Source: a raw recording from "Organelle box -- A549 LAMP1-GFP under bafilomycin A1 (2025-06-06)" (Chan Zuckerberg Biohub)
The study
Live A549 human lung adenocarcinoma cells, endogenously GFP-tagged at LAMP1 (a lysosome marker), were given bafilomycin A1 (5 or 50 nM), which blocks lysosomal acidification, or the vehicle DMSO, about 3 h or 20 h before imaging on a spinning-disk confocal. Nine fields were filmed per condition.

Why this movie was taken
It is one field of a vehicle control: uninfected cells, well 01, DMSO given 20 h before the first frame, no bafilomycin. Top left: LAMP1-GFP. Top right: brightfield, one plane. Bottom left: nuclear stain. Bottom right: merge, GFP green and nuclei magenta. There are only 4 frames, at 20, 21.65, 22.65 and 23.65 h after treatment; cells can move, divide or detach unseen between them. 0.349 µm per pixel. GFP is a maximum projection that may not span the cells' whole depth. Fluorescence is reduced in size and shown at fixed contrast with gamma 0.7; the brightest parts can saturate. Bleaching, drift and focus are uncorrected. Fields of one well may overlap. The field was not chosen for what it shows.

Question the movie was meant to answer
In cells given only vehicle, what do the LAMP1-GFP signal, the nuclei and the cell shapes look like, and do they change over the four time points?

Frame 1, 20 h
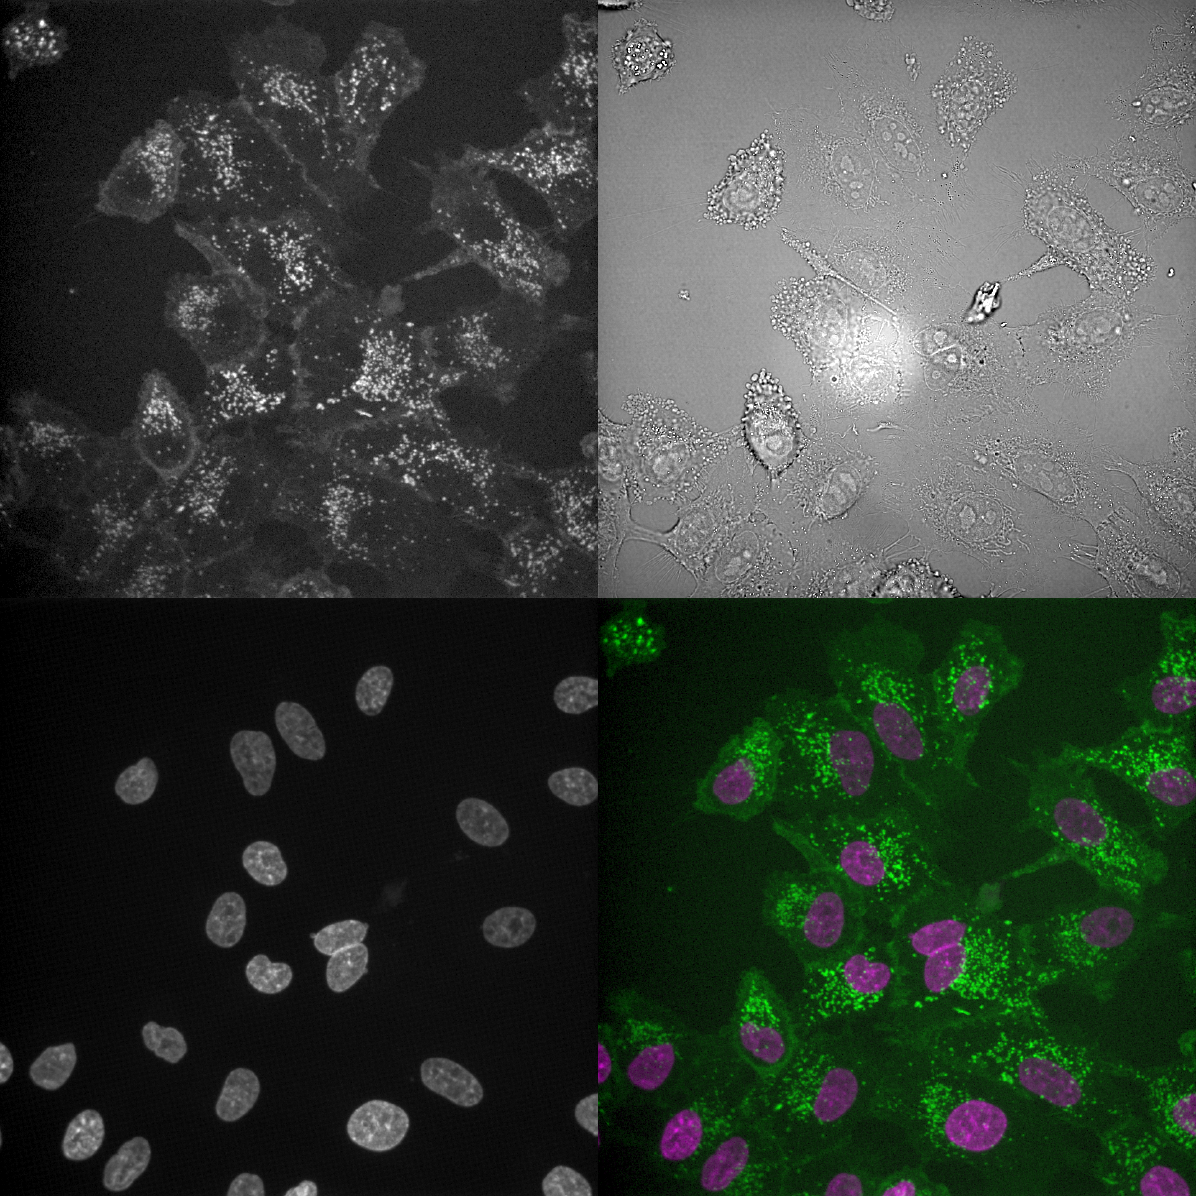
These A549 cells carry GFP on LAMP1, a heavily glycosylated protein of the late endosome and lysosome membrane. Lysosomes normally receive endocytic and autophagic cargo, and the proton-pumping V-ATPase acidifies them so that their hydrolases can work. Dynein draws them along microtubules toward the cell centre and kinesins carry them outward. Bafilomycin blocks the V-ATPase; these cells received only DMSO, so they give the baseline. LAMP1 marks the compartment, not its pH, so acidity cannot be read here.

After 20 h in vehicle, most cells are spread and attached, with many small, separate LAMP1 puncta gathered beside the nucleus and thinning toward the edge, a typical juxtanuclear distribution. Fainter LAMP1 signal outlines the cells, probably from protein at the plasma membrane or in transit, plus some autofluorescence.

Most nuclei are smooth ovals in interphase, and no condensed mitotic chromosomes are evident. Two nuclei press together beside one dense lysosome cluster, suggesting a binucleate cell, though closely apposed neighbours are possible; another nucleus is notched and one is bilobed. Several cells have beaded margins. Two of them, at the upper left and lower left, are compact and refractile, but others are broadly spread, so beading alone does not mean poor attachment; it also occurs at the first time point in other wells, with or without bafilomycin, so it may follow handling. One small isolated body holds coarse LAMP1 spots but no detectable nucleus, perhaps a cell fragment or dying cell.

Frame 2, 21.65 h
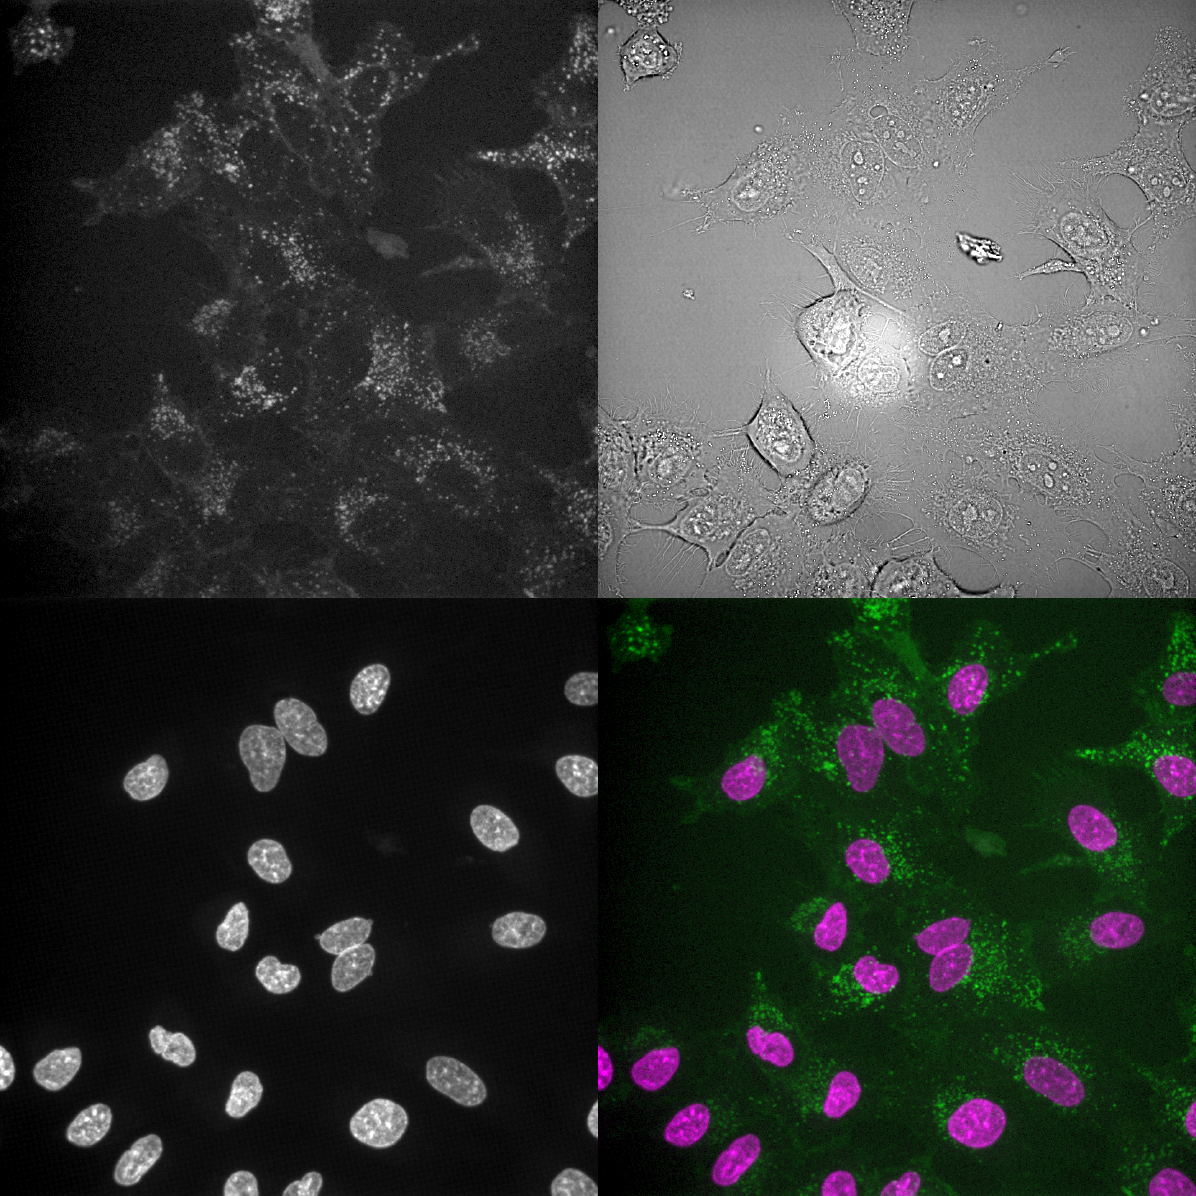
The cells are remodelling their edges by crawling, spreading and contracting, while their lysosomes stay as separate puncta, mostly beside the nucleus. The beaded fringes have largely gone. The compact, beaded cell at the upper left of the group has flattened and put out thin processes, so its earlier state was reversible rather than a step toward death. A cell near the top has extended a long process with LAMP1 puncta along it, probably carried outward on microtubules, and another cell, rich in LAMP1, has moved in from the top edge. Other cells have drawn in behind sharp refractile rims. In two of them the nuclear outline has shrunk by about a third, probably because a less flattened cell presses less on its nucleus; the lower-left cell, already compact at 20 h, has kept its nuclear size.

Two nuclei that were apart now touch, so apposition alone does not prove binucleation; the earlier pair stayed together, which still fits it. No mitotic figures are visible.

Punctate LAMP1-GFP has fallen to roughly 55% of its 20 h level around most nuclei, and bleaching or focus could explain this without lysosome loss. Total nuclear stain per nucleus has about doubled, including in flat nuclei of unchanged area, so this is probably continued dye uptake, not chromatin condensation.

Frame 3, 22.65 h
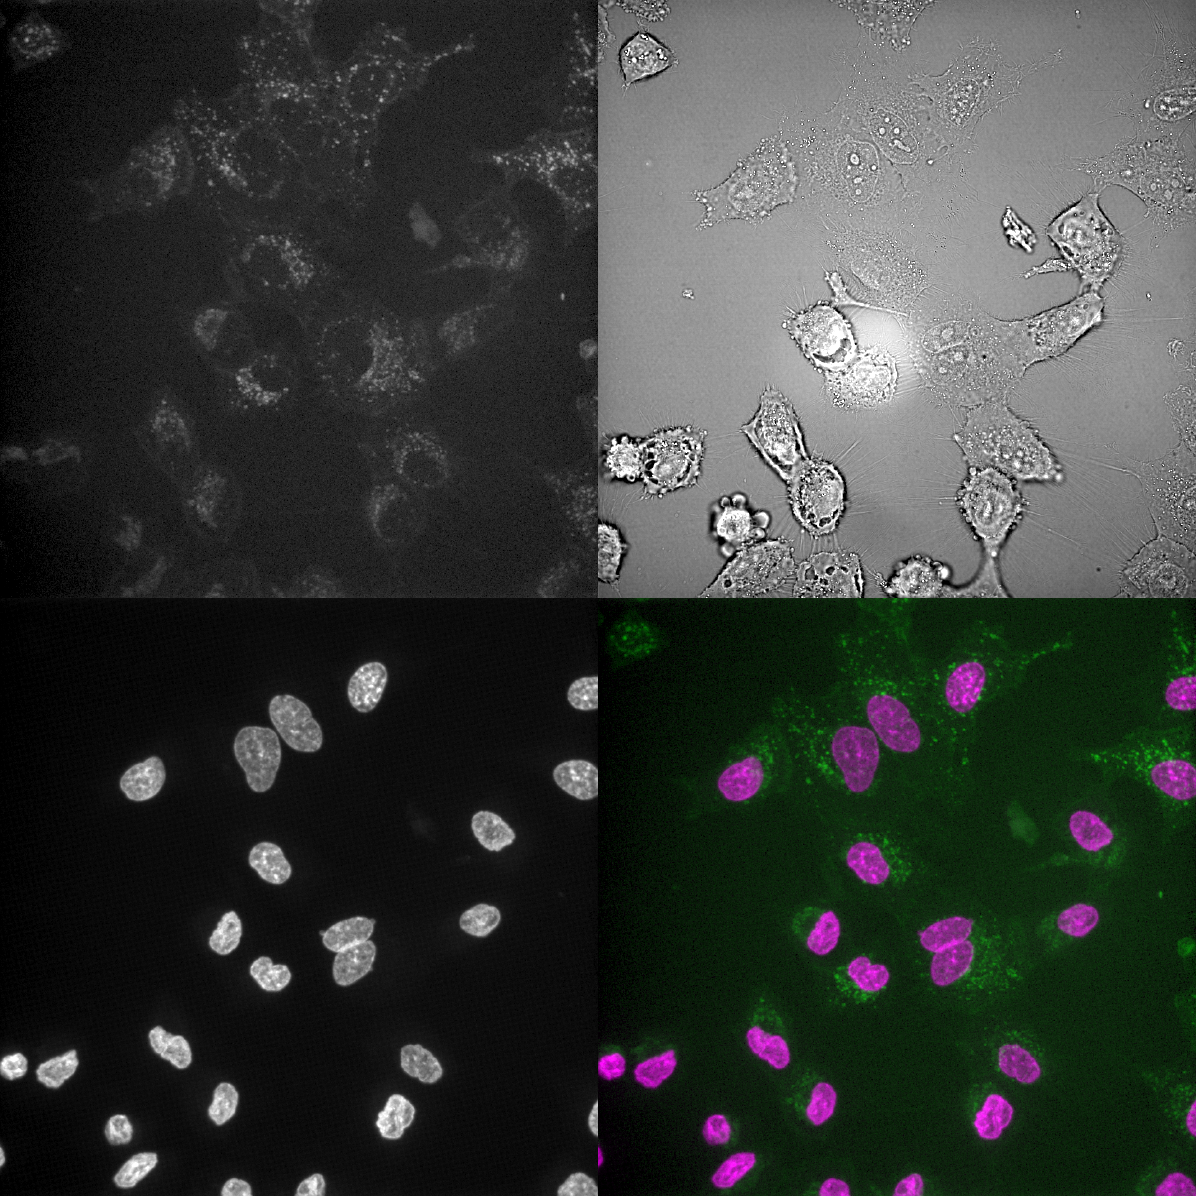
Many cells are now contracting and losing their spread shape, so the retraction seen in the last interval looks like the start of a wider response. Most cells in the lower half and two at right have thickened or pulled into compact, refractile bodies, leaving long retraction fibres still anchored to the substrate. Several carry round blebs, which probably form where actomyosin pressure lifts membrane off the cortex. Clear, vacuole-like spaces have appeared inside several contracting cells without a visible LAMP1 rim; they could be swollen vacuoles or pockets trapped as the cell folds inward. Half of the nuclei that can be followed have lost over 30% of their 20 h outline, and some are wrinkled or lobed, as known for nuclei of poorly spread cells, whose lamina stores its excess area in folds (PMC10308086). Chromatin is not condensed into mitotic figures, so this is not mitotic rounding, and nuclei have not fragmented, though early apoptosis in the most blebbed cells is possible.

Cells at the top and along the lower right edge stay flat, and the suspected binucleate cell keeps its nuclear pair.

LAMP1 puncta crowd closer to nuclei in contracted cells. LAMP1-GFP has dimmed in spread cells too, so bleaching or focus remains likely. Because this is vehicle, imaging stress (light, dye, temperature or medium) is a plausible cause, but untested.

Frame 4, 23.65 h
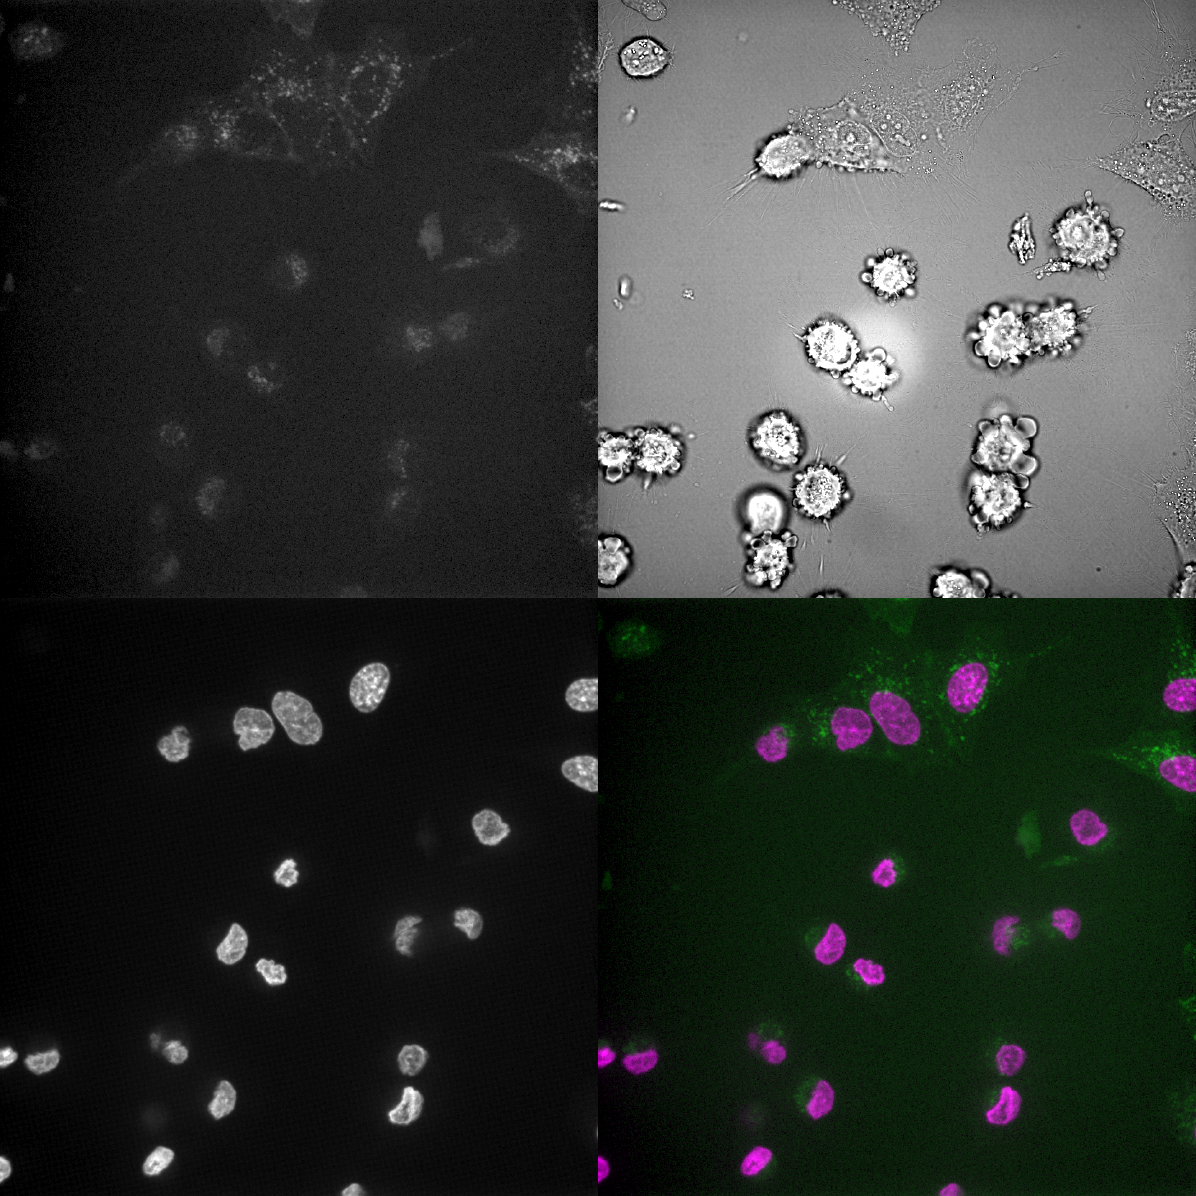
The contraction has spread to most cells in the field, which are now rounded and heavily blebbed, with few long retraction fibres left. Actomyosin contraction outrunning adhesion probably drives this. One cell has a blurred nucleus and a smooth, bright outline, so it is probably lifting off. The response has reached the top group: the upper-left cell has rounded for the first time, its nuclear outline halved, so its earlier spreading did not protect it, and a neighbour that was flat an hour ago is drawing in, its nucleus now smaller and notched.

Nuclei in rounded cells are smaller and crumpled, and several are crescents around an organelle-filled cell centre. Their total stain has also fallen to about half since 22.65 h, while nuclei of flat cells keep theirs. Part of each raised nucleus may therefore lie outside the imaged depth, making outlines look smaller or incomplete, though DNA or dye loss is possible. One has a faint separate piece, either a fragment or an out-of-focus lobe. Apoptosis is now more likely, but classic condensed chromatin beads are absent and no death marker was used. The suspected binucleate cell has become one round body with a single resolvable nuclear outline, perhaps two overlapping nuclei.

Remaining flat cells, mainly at the top and right, keep scattered LAMP1 puncta; in rounded cells LAMP1 forms a small cap beside the nucleus. With no bafilomycin present, these late frames are a poor healthy baseline.

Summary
LAMP1 marks late endosomes and lysosomes, whose position reflects motor transport along microtubules and whose crowding also depends on cell shape. At 20 h, most A549 cells are spread, with smooth interphase nuclei and separate puncta beside them; several have beaded margins and two of these are compact. By 21.65 h, the compact upper-left cell has flattened and another cell has extended a process carrying puncta, while others have begun to retract. By 22.65 h, most cells in the lower half and two at right have contracted, leaving retraction fibres and, in several, blebs and clear internal spaces; half of the tracked nuclei have lost over 30% of their outline. By 23.65 h, most cells are round and blebbed (14 of 16 tracked nuclei have shrunk this much), with crumpled or crescent nuclei and LAMP1 gathered in a small cap. Flat cells, mainly at the top and right, keep scattered puncta. Probably contractility overcame adhesion, but the trigger is unknown. Mitotic figures are never evident. LAMP1-GFP dims in both flat and rounded cells, so dimming does not require rounding.

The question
The movie answers clearly for morphology and partly for LAMP1. The 20 h frame shows the expected vehicle appearance: mostly spread cells, oval nuclei and juxtanuclear puncta. The cells do change: edges remodel by 21.65 h, contraction is widespread at 22.65 h, and most cells are rounded at 23.65 h, with smaller, deformed nuclei. LAMP1 compacts as cells round. Its punctate signal falls to about 0.4 of the start in the two tracked cells that stay flat, matching other fields where cells stay flat, so bleaching or another shared imaging effect probably accounts for much of the loss; the lower value in rounded cells, about 0.23, adds focus, crowding or real loss. The nuclear stain about doubles early, probably through dye uptake. Late frames therefore make a poor healthy baseline. Vehicle alone does not explain the rounding: a second field of this well rounds even earlier, but two others and a 3 h vehicle field stay mostly spread, as does a field given 50 nM bafilomycin for 20 h. LAMP1 does not report acidification.

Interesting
1. Rounding is staggered within the field (lower cells first, some top and right cells still flat) and uneven between fields of one well. In the two fields that round, nuclear stain had already risen about twofold by 21.65 h, against 1.0- to 1.4-fold in four fields that stay mostly flat. Faster dye entry, local light dose or an already failing membrane could link the two. DNA dyes can stress live cells (PMC5962532), but within this field the flat survivors took up as much dye, so dye alone is not sufficient. The association is clear but rests on few fields; the cause is unknown. Compare unilluminated, dye-free and DMSO-free fields, filming faster with a caspase reporter and a membrane-integrity dye.

2. Several nuclei curve around the organelle-filled centre in rounded cells, with LAMP1 in the hollow. Loss of spreading lets the lamina fold, and centrosome-directed packing could indent it; early apoptosis is an alternative. Total stain in these nuclei halves in the last hour, so part may lie outside the imaged depth and some outlines may be incomplete. The mechanism is a guess. Image lamin, microtubules and centrosomes in 3D, with and without a myosin inhibitor.

3. The nucleus with a faint separate piece at 23.65 h was already bilobed in earlier frames. That favours an out-of-focus lobe over new apoptotic fragmentation, with moderate confidence. Z-stacks with lamin and a caspase reporter would distinguish them.

